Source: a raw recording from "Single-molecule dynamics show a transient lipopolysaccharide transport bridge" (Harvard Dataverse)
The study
LPS is carried from the inner to the outer membrane by the Lpt proteins. The authors label one subunit at a time (LptA, B, C, D or E) with a dye and film single molecules by TIRF microscopy, which lights only the side of each cell next to the coverslip. The bacteria are inferred to be live Escherichia coli. Fast movies serve for tracking, slower ones for spot lifetimes.

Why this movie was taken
It is one of several lifetime recordings of labelled LptA, the periplasmic subunit, in untreated cells; no stimulus is recorded. Grey is labelled LptA (tag and exact dye unknown); cell outlines are not shown. Single panel: 150 consecutive frames, 0.50 s apart, 0 to 74.8 s, the start of a 400-frame, 200 s recording. The crop is 30.7 µm wide (0.080 µm per pixel), chosen as spot-rich and enlarged 2x, with light smoothing, static background subtraction and fixed contrast; the brightest objects saturate. No bleach or drift correction. Spots are diffraction-limited; they can also vanish by bleaching, blinking or leaving the lit zone, and some may be dye on the glass.

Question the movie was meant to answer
How long does each LptA spot remain visible, and what does its position do during that time?

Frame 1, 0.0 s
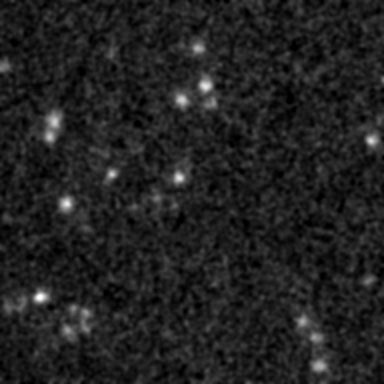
E. coli builds the outer leaflet of its outer membrane from LPS, which is made at the inner membrane and has to cross the watery periplasm. Other work shows that the ATP-driven LptB2FGC complex extracts LPS and pushes it along a protein bridge to LptD/E, which inserts it at the cell surface. LptA is the soluble middle of that bridge, docking to LptC on one side and LptD on the other. Because it holds on only by these contacts, how long a molecule stays in place could report how long a bridge lasts, and this untreated recording probes that.

At the start, well over a dozen labelled LptA spots are visible, several of them compact and round. A freely diffusing periplasmic protein should blur into haze during a typical exposure, so these molecules are probably held, perhaps in bridges, although one frame cannot show dwell time and some may be dye stuck to the glass. Fainter, irregular patches could be mobile, out-of-focus or partly bleached molecules. Some spots lie in small groups, such as a row of three spanning roughly 4 µm, which would fit within one or two cells, but without outlines that is a guess. The brightest may contain more than one LptA.

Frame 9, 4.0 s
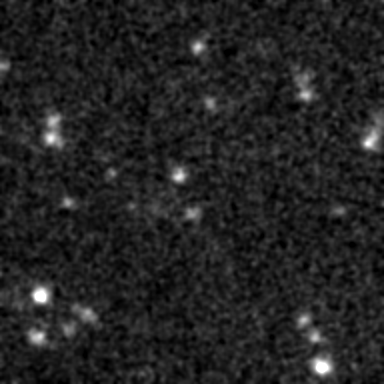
LptA is behaving as two populations: molecules held in place for seconds and molecules still roaming. The central spot, the row of three and several others keep their positions throughout the 4 s, as expected if LptA is docked in bridges, though dye on glass would look the same.

Elsewhere LptA is mobile. Just below the central spot, signal alternates between compact and hazy and shifts by 1 to 2 µm, probably one or a few molecules moving within a cell and pausing briefly. At the right-hand edge, a spot disappears by 1.5 s and returns by 3.5 s as a bright streak, so loss of a spot need not mean bleaching.

Two neighbouring upper spots vanish, one by 0.5 s and the other by 1.5 s; release and bleaching cannot be separated here. A new spot appears at lower left by 1.5 s and stays, consistent with capture. The lowest spot of the row brightens abruptly by 1.5 s and remains bright, perhaps because a second LptA arrived within the diffraction limit, or the dye changed state.

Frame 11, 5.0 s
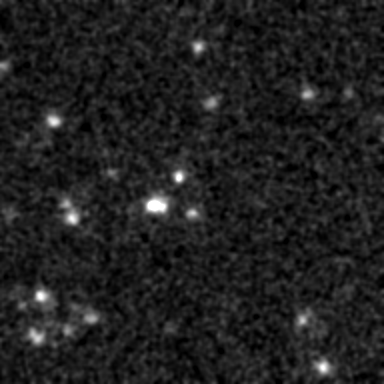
LptA molecules keep exchanging between held and unheld states. About 3 µm from the central spot, where only haze lay at 4.0 s, a compact bright spot appears by 4.5 s and is brighter and elongated by 5.0 s. Roaming LptA has probably been captured there, and the elongation suggests two or more molecules lying close together or one moving during the exposure; dye landing on the glass could look similar. Farther left, a faint spot brightens and then resolves into two about 1.3 µm apart, consistent with a second molecule arriving nearby.

Losses occur too. The middle spot of the row of three is gone by 4.5 s, and the lower of the upper-left pair is gone by 5.0 s while its partner stays. Such independent loss argues against a whole cell leaving the lit zone, but not against bleaching or blinking. The right-edge streak fades away, fitting a mobile molecule. The central spot holds its place, as expected for a longer-lived bridge or for fixed dye, while its lower neighbour, dim but compact since about 3.5 s, now keeps one position too.

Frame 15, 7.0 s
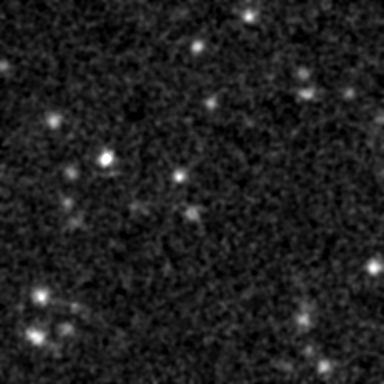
LptA is showing a wide range of residence times, with one bright stop ending within about a second while other molecules stay put. Beside the central spot, the bright pair or cluster that appeared at 4.5 s collapses to haze by 5.5 s and is only a faint smear afterwards. Haze left behind fits LptA letting go and roaming the same cell better than every dye bleaching, so the capture suggested earlier was brief, perhaps a weak or incomplete docking.

LptA also arrives elsewhere: a partner appears above the upper-right spot by 5.5 s and stays, and bright spots appear near the top by 6.0 s, left of centre by 6.5 s and at the right edge by 7.0 s. The left-of-centre one lies about 1.2 µm from a fainter spot, so it may be that molecule relocated or a newcomer.

At lower left, a held spot gains a broken tail at 6.0 to 6.5 s, then rounds up, probably as mobile LptA passes along the same cell. The central spot persists, so it has outlasted these exchanges.

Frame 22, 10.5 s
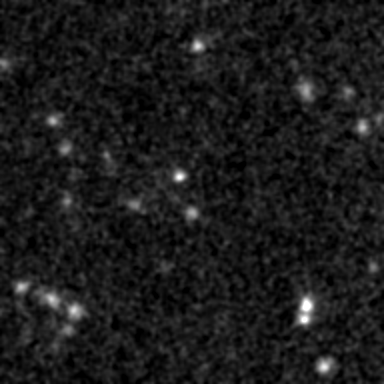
LptA keeps cycling between stops and roaming, often within a second. Left of centre, the bright stop is gone at 7.5 s, and at 8.0 s LptA shines about 1 µm away, almost on top of the fainter spot already there, and has faded by 9.0 s. One molecule may have let go and rebound nearby, though the resident dye could simply have brightened. Below the central spot, LptA stops briefly at 9.0 s and is only haze by 10.0 s. The central spot and its lower neighbour stay put.

At lower right, LptA is captured beside the top member of the original row, which has held since the start: signal builds from 8.0 s and resolves by 10.5 s into two bright spots about 1.1 µm apart, so at least two held LptA probably share one cell. In the lower-left group, the two brightest stops are lost or displaced, while others form a line nearly 5 µm long, perhaps along one or two cells.

The spot near the top is gone by 7.5 s, and the lower of the two upper-centre spots by 10.0 s, through release, bleaching or blinking; the upper one stays. The partner above the upper-right spot has lost its separate stop by 8.5 s.

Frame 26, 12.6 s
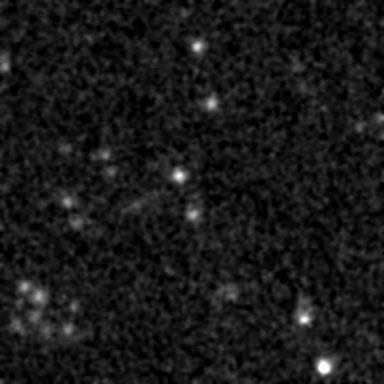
LptA again shows brief stops that dissolve into motion. Left of the central spot, a molecule docks faintly, sharpens and brightens to 12.0 s, then gives way by 12.6 s to a faint streak about 3.7 µm long. That is roughly one cell's length, so it has probably let go and swept along the periplasm during one exposure; bleaching beside another mobile molecule could look similar. Farther left, a bright stop seen at 11.0 and 11.5 s is haze by 12.0 s, and one just below the central spot lasts a single frame. Such short visits could be incomplete docking.

At upper centre, the lower spot lost at 10.0 s is back by 11.5 s within about 0.03 µm of its old position, and stays. So exact a return points to a blinking dye, or to recapture at one fixed site, rather than a search along the cell. At lower right, the pair's upper member is lost by 11.5 s while its older neighbour holds. The upper-left spot and the bright upper-right one are gone by 11.0 s or soon after, through release or bleaching.

The lower-left line has broken into faint spots spread over about 4.7 by 3.5 µm, too broad for one cell, so several cells probably lie there. The central spot persists.

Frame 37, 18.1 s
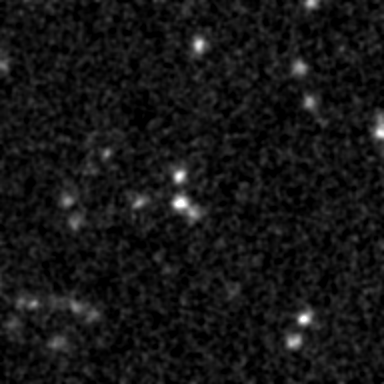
LptA is still docking and releasing, with stops from under about a second to many seconds. The molecule that seemed to sweep along its cell left of the central spot is seen again in nearly the same place: compact at 13.6 s, almost lost by 16.1 s, smeared at 17.1 s and compact at 18.1 s. This favours release and rebinding over bleaching, though another LptA could have arrived.

Between the central spot and its lower neighbour, LptA is captured by 15.1 s, flares at 16.1 s, then dims but holds, perhaps two molecules becoming one. At lower left, a faint stop flares at 14.6 and 15.1 s, then fades. An upper-right stop appears only at 14.6 s.

At lower right, the bottom spot dims from 14.6 s and leaves haze by 17.1 s, fitting release, while LptA appears and stays about 3 µm away. The lower upper-centre spot is lost by 16.1 s. The central spot has lasted 18 s: a long-lived bridge or dye on glass.

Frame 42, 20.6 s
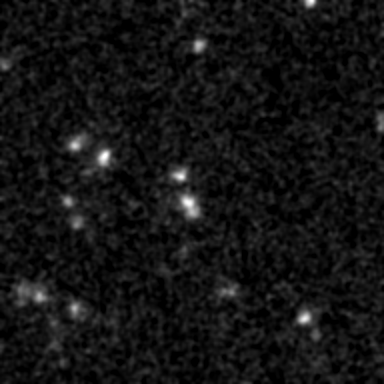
LptA keeps exchanging between held and roaming states, but one set of losses looks coordinated. Left of the central spot, the recurrent molecule stretches at 18.6 s, smears by 19.1 s and is nearly gone by 20.1 s, fitting another release into the periplasm, with bleaching or loss from the lit zone possible once the haze fades. Farther left and above, LptA is captured by 20.1 s, and a faint stop about 2.4 µm away brightens sharply at 20.6 s, suggesting a second arrival or a dye recovering.

Between the central spot and its lower neighbour, LptA flares to saturation at 19.6 s, then dims with its peak about 0.6 µm nearer that neighbour. A new molecule has probably docked as the old one was lost, though a bound complex could have shifted.

Both upper-right stops vanish by 19.1 s, perhaps by chance or because a shared cell tilted away. At lower right, a held spot becomes haze by 19.1 s, and a faint stop appears about 1.8 µm away by 20.1 s, possibly rebinding. The central and upper-centre molecules stay held.

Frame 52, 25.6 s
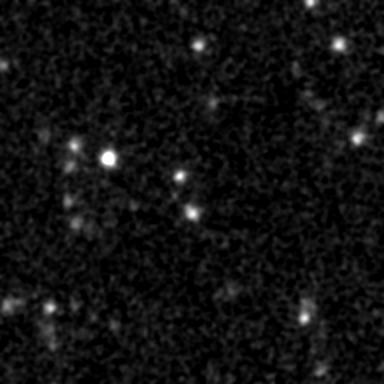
LptA stops are being replenished as fast as they are lost: about 20 are visible at a time, as at the start, so bleaching is not yet thinning them. The hazy background has faded meanwhile, so unresolved dye may still be bleaching. At upper right, LptA is captured by 23.1 s and again, about 7.6 µm away, by 24.1 s, and both stay. At that distance they probably sit in different cells, and their staggered arrival gives no support to one tilting cell bringing both into view. Between them, LptA shows as shifting spots and then a faint broken trail, fitting a mobile molecule.

Farther left, the stop that had just brightened saturates by 21.6 s and stays saturated, suggesting several LptA together, though clipping prevents counting. Left of the central spot's lower neighbour, two faint stops at 22.1 s are gone by 23.1 s, another short visit.

The LptA captured between the central spot and that neighbour is lost by 25.6 s, through release or bleaching, while both older spots hold. Such independent loss suggests separately held molecules. The lower-left group keeps rearranging.

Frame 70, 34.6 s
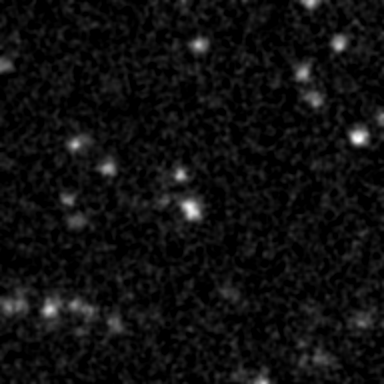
LptA's brightest cluster is lost after fading for a few seconds. Left of the central spot, it dims from about 26 s, dips at 28.1 s, recovers at 28.6 s and is gone between 29.1 and 29.6 s. Fading could mean several molecules leaving or bleaching in turn, but the dip and abrupt end fit one or a few blinking dyes as well. About 2.3 µm away, a faint LptA stop that arrived by 27.1 s brightens just after the cluster ends, by 30.1 s, and is lost by 32.1 s. A released molecule may have joined it, but it began before the cluster vanished, so the whole cluster did not simply relocate. At 34.1 and 34.6 s LptA stops again about 0.7 µm from the old site.

At upper right, two LptA stops about 2.8 µm apart are seen at 31.6 s, dissolve into a faint trail by 32.1 s, and are followed by stops nearby, one at 33.6 s and the second only at 34.6 s. Separate captures in one or two cells explain this better than a cell rocking in the lit zone, which should bring both back together.

At lower right, the LptA held since the start is lost by 29.1 s, leaving haze, which fits release. The central spot persists, while its lower neighbour elongates at 34.6 s, probably through a new arrival.

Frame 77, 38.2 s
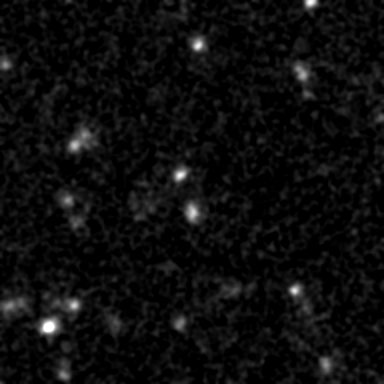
LptA is cycling between docked and free states near the central spot. Just left of its lower neighbour, LptA stops at 35.1 s, spreads into haze about 2 µm away by 36.1 s, stops again by 37.1 s within about 0.4 µm of the first site, then is haze once more. This probably reflects repeated release and rebinding at a nearby or shared site, although a different molecule could have made the second visit.

At lower left, LptA appears by 35.1 s about 1.4 µm from a held spot and saturates by 37.1 s, while the older spot fades and is lost by 38.2 s. Their overlap rules out simple relocation of one molecule, but released LptA could have joined the newcomer.

The stop near the former cluster's site is gone by 35.1 s, so it was only a brief visit. At upper right, the two bright stops that arrived together within a second around 23 s end separately, by 36.1 s and 38.2 s, after about 13 and 14 s in place, through release or bleaching. New stops at lower right persist. The central spot remains.

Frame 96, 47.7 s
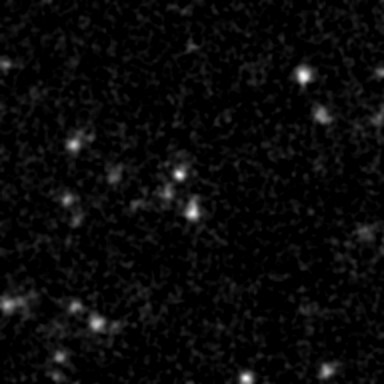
LptA is returning to places it has recently left, as if some docking sites are used repeatedly. At upper right, the stop lost at 36.1 s is back by 38.7 s within about 0.03 µm and lasts to 43.2 s; a match this exact fits one fixed site or a blinking dye. At lower left, a stop at 43.2 s is gone by 44.7 s, LptA shows about 1.5 µm away at 45.2 s and about 1.3 µm away beside a long-held spot at 46.2 s, and the first position is filled again by 47.2 s. Release and rebinding by one LptA fits, but so would several molecules. At the bottom edge, a stop is absent at 46.2 s and back by 46.7 s.

The saturated lower-left cluster dims by 38.7 s and leaves only haze by 44.7 s, fitting successive release or bleaching. Beside the central spot's lower neighbour, LptA visits at 40.7 to 41.7 s and flares again at 45.7 s.

The upper-centre LptA, in view since the recording began, is lost within one frame by 46.2 s: a dwell of at least 45.7 s, its abrupt end fitting a single molecule released or bleached. The top-edge stop, held about 30 s, ends by 46.7 s, while an upper-right one brightens. A saturated flash in the 47.2 s frame alone outshines every spot and is probably not LptA. The central spot persists.

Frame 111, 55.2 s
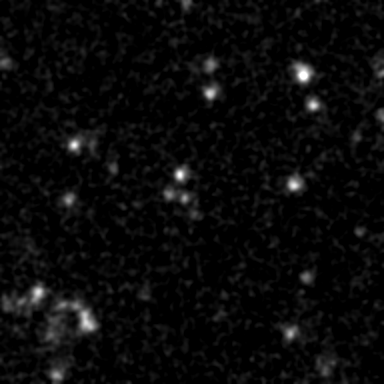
A long LptA stop has ended. The central spot's lower neighbour, held since about 3.5 s, is elongated or double at times through 50.2 s, still bright at 51.2 s and only a trace by 51.7 s. This suggests that the last of one or two bound molecules released or bleached, after about 48 s if one molecule held throughout. LptA brightens about 2.3 µm away from 52.7 s, but that site was visited earlier, so transfer is only one option. The central spot remains for 55 s.

New captures offset losses: one right of centre by 49.7 s that stays, and one at upper right by 51.7 s, about 1.5 µm from a stop lost by 49.2 s. A pair stands out at upper centre at 55.2 s. The bottom-edge stop smears and is gone by 51.2 s.

At lower left, haze grows by 54.2 s and becomes a broken arc at 55.2 s, while the long-held spot stretches. Several LptA are probably moving along neighbouring cells; one release cannot supply this much signal, so others entered the lit zone or recovered fluorescence.

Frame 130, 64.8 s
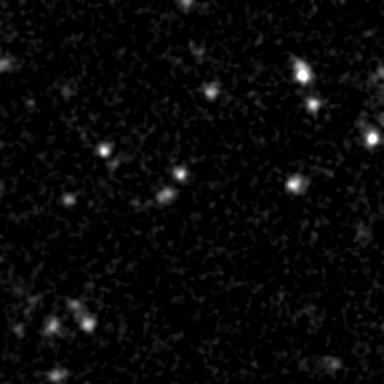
LptA is hopping between nearby holding points, while another long stop ends. Left of the central spot, LptA held since about 20 s at one place is lost by 60.2 s, a dwell of roughly 40 s closed by release or bleaching. At the right edge, a molecule stops by 61.7 s, smears at 63.3 s and is compact again about 1 µm away by 64.8 s, fitting release, a short search and recapture in one cell, though a second LptA could have replaced it. At upper right, the saturated spot elongates from 60.2 to 63.3 s, then mostly loses its added end: a second LptA probably docked within about 1 µm and left or bleached.

At lower left, the arc resolves into separate stops by 56.7 to 58.2 s, then thins to a few, as if roaming LptA was captured and then lost. At lower right, three stops vanish between 56.7 and 58.2 s; one had already shifted about 1 µm. Chance losses or a tilting cell could explain this, since stops elsewhere hold.

Beside the central spot, LptA has now held for about 12 s at an often-visited site, while its partner is gone by 56.7 s. The central spot persists at 65 s.

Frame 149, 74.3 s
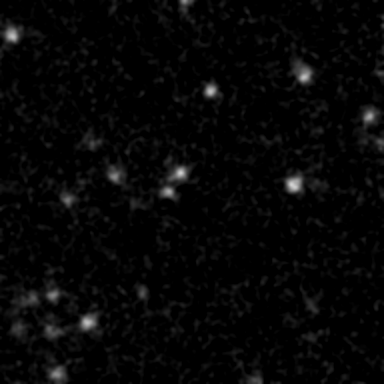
LptA still splits into long-held and brief-stopping molecules. Left of the central spot, a second stop flickers about 2 µm from a held one between 66.8 and 68.3 s, and the held one dims by 71.3 s. LptA then docks about 2 µm away at 71.8 s, and at 72.8 s two saturated spots sit about 1.8 µm apart, the upper shifted about 0.5 µm from the old site. By 74.3 s only the lower remains, faint, with haze above. Several LptA probably gathered and dispersed, since one molecule cannot make both spots, though dye recovery followed by bleaching could look similar.

At the right edge, LptA leaves its stop by 67.8 s and is held about 1.9 µm away from 69.3 s, fitting rebinding or replacement. At lower right, smears flank a compact stop that lasts from 70.3 to 71.8 s, consistent with a roaming molecule pausing. At upper right, the stop beside the saturated spot ends by 68.8 s after about 17 s, and the saturated spot itself, clipped since about 47 s, dims by 73.3 s to a lower steady level, as if some of several LptA left or bleached.

The right-of-centre spot has now lasted 24 s. The central spot has lasted 74 s despite turnover around it: a very stable bridge, unseen exchange at one site, or dye on glass. A left-edge spot also in view since the start ends by 73.8 s.

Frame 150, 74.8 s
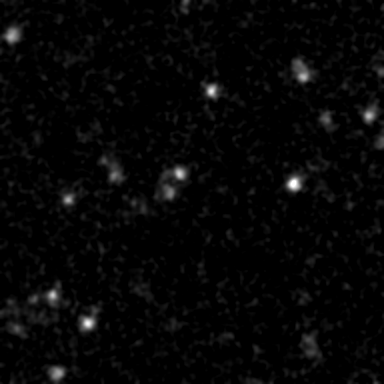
LptA stays split between held and mobile molecules, and half a second is enough to reshuffle only the mobile ones. The central spot, the right-of-centre spot and the brightest lower-left spot hold their places. Next to the central spot, its partner, held about 22 s, spreads into a dimmer patch with a faint arc toward it, as if LptA is loosening or a second molecule is passing in the same cell. At lower left, one weak stop becomes haze, and an isolated one to its right also smears out, fitting release, though bleaching beside mobile LptA could look similar. At lower right, the streak is lost and a diffuse patch shows about 3.4 µm away, probably roaming LptA. A faint stop appears left of the right-edge spot, but one frame cannot establish capture.

The central spot has lasted the whole 75 s, and so has a dimmer one about 9 µm to its left; both are only lower limits because start and end are unseen. Brief stops could be partial docking and long ones complete bridges, but visible lifetime also includes bleaching, and dye on glass remains possible.

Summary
E. coli moves LPS to its surface along Lpt protein bridges, in which LptA is the soluble middle piece, able to dock, hold or drift off. In this movie LptA behaved as held and roaming molecules, apparently exchanging over 75 s. Some stops lasted a second or less: a bright pair about 3 µm from the central spot appeared at 4.5 s and was haze by 5.5 s. Others lasted tens of seconds: the upper-centre spot from the start to 45.7 s, the central spot's lower neighbour from about 3.5 to 51 s, one farther left from 20 to 60 s, and a right-of-centre spot from 49.7 s to the end. The central spot and a dimmer one about 9 µm to its left persisted throughout. New stops kept replacing lost ones, so the number visible stayed near 20 while the hazy background faded. Clusters formed and dispersed, as left of the central spot between about 20 and 29 s. Streaks and haze after several stops fit release into the periplasm.

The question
Partly answered. Visible stops range from one frame (0.5 s) to over 40 s, and at least 75 s for two spots whose start and end are unseen. While held, LptA mostly stays within a fraction of a micrometre; the two full-length spots shift about 0.25 µm the same way, which is drift. Mobile LptA smears or reappears 1 to 2 µm away (36.1, 63.3 to 64.8 s), or sweeps nearly 4 µm (12.6 s). The longest spots need caution: two other LptA recordings each hold two full-length spots, an LptB recording one, and an LptC recording one lasting 71 s, so they are not special to LptA and may be dye on glass. The movie cannot give true binding times, because bleaching, blinking, replacement and dye on glass are not separated, and bridges are not identified.

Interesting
1. LptA repeatedly returns to the same places. An upper-centre spot came back after 2 s (9.5 to 11.5 s) and an upper-right one after 3 s (35.6 to 38.7 s), each within about 0.03 µm. Left of the central spot, two places about 1.3 µm apart are visited again and again. Lasting LptC or LptD/E sites could recapture LptA, but returns this exact also suit blinking dye. Confidence is moderate for the revisits and low for recapture. Test by imaging labelled LptD with LptA, by mutating the LptA contacts, and by measuring blinking in fixed cells.

2. Stops seem to include brief and long classes, perhaps one-sided docking versus complete bridges. The isolated LptC-LptA contact is weak, about 4 µM in earlier work [PMC5575297], so partial docking could be brief. Confidence is low without fitted lifetimes. Test by varying the frame interval to correct for bleaching, and by comparing mutants that lose only the LptC or LptD contact. Dye-only controls would expose glass-bound spots.

3. LptA sometimes gathers into saturated spots that later dim or vanish (26 to 29.6 s, 38.7 to 44.7 s, 72.3 to 73.3 s). Several bridges could lie within the diffraction limit, or LptA oligomers, which form in solution [PMC5575297]. Confidence is low because of clipping. Test with unsaturated step counting and two-colour LptA.

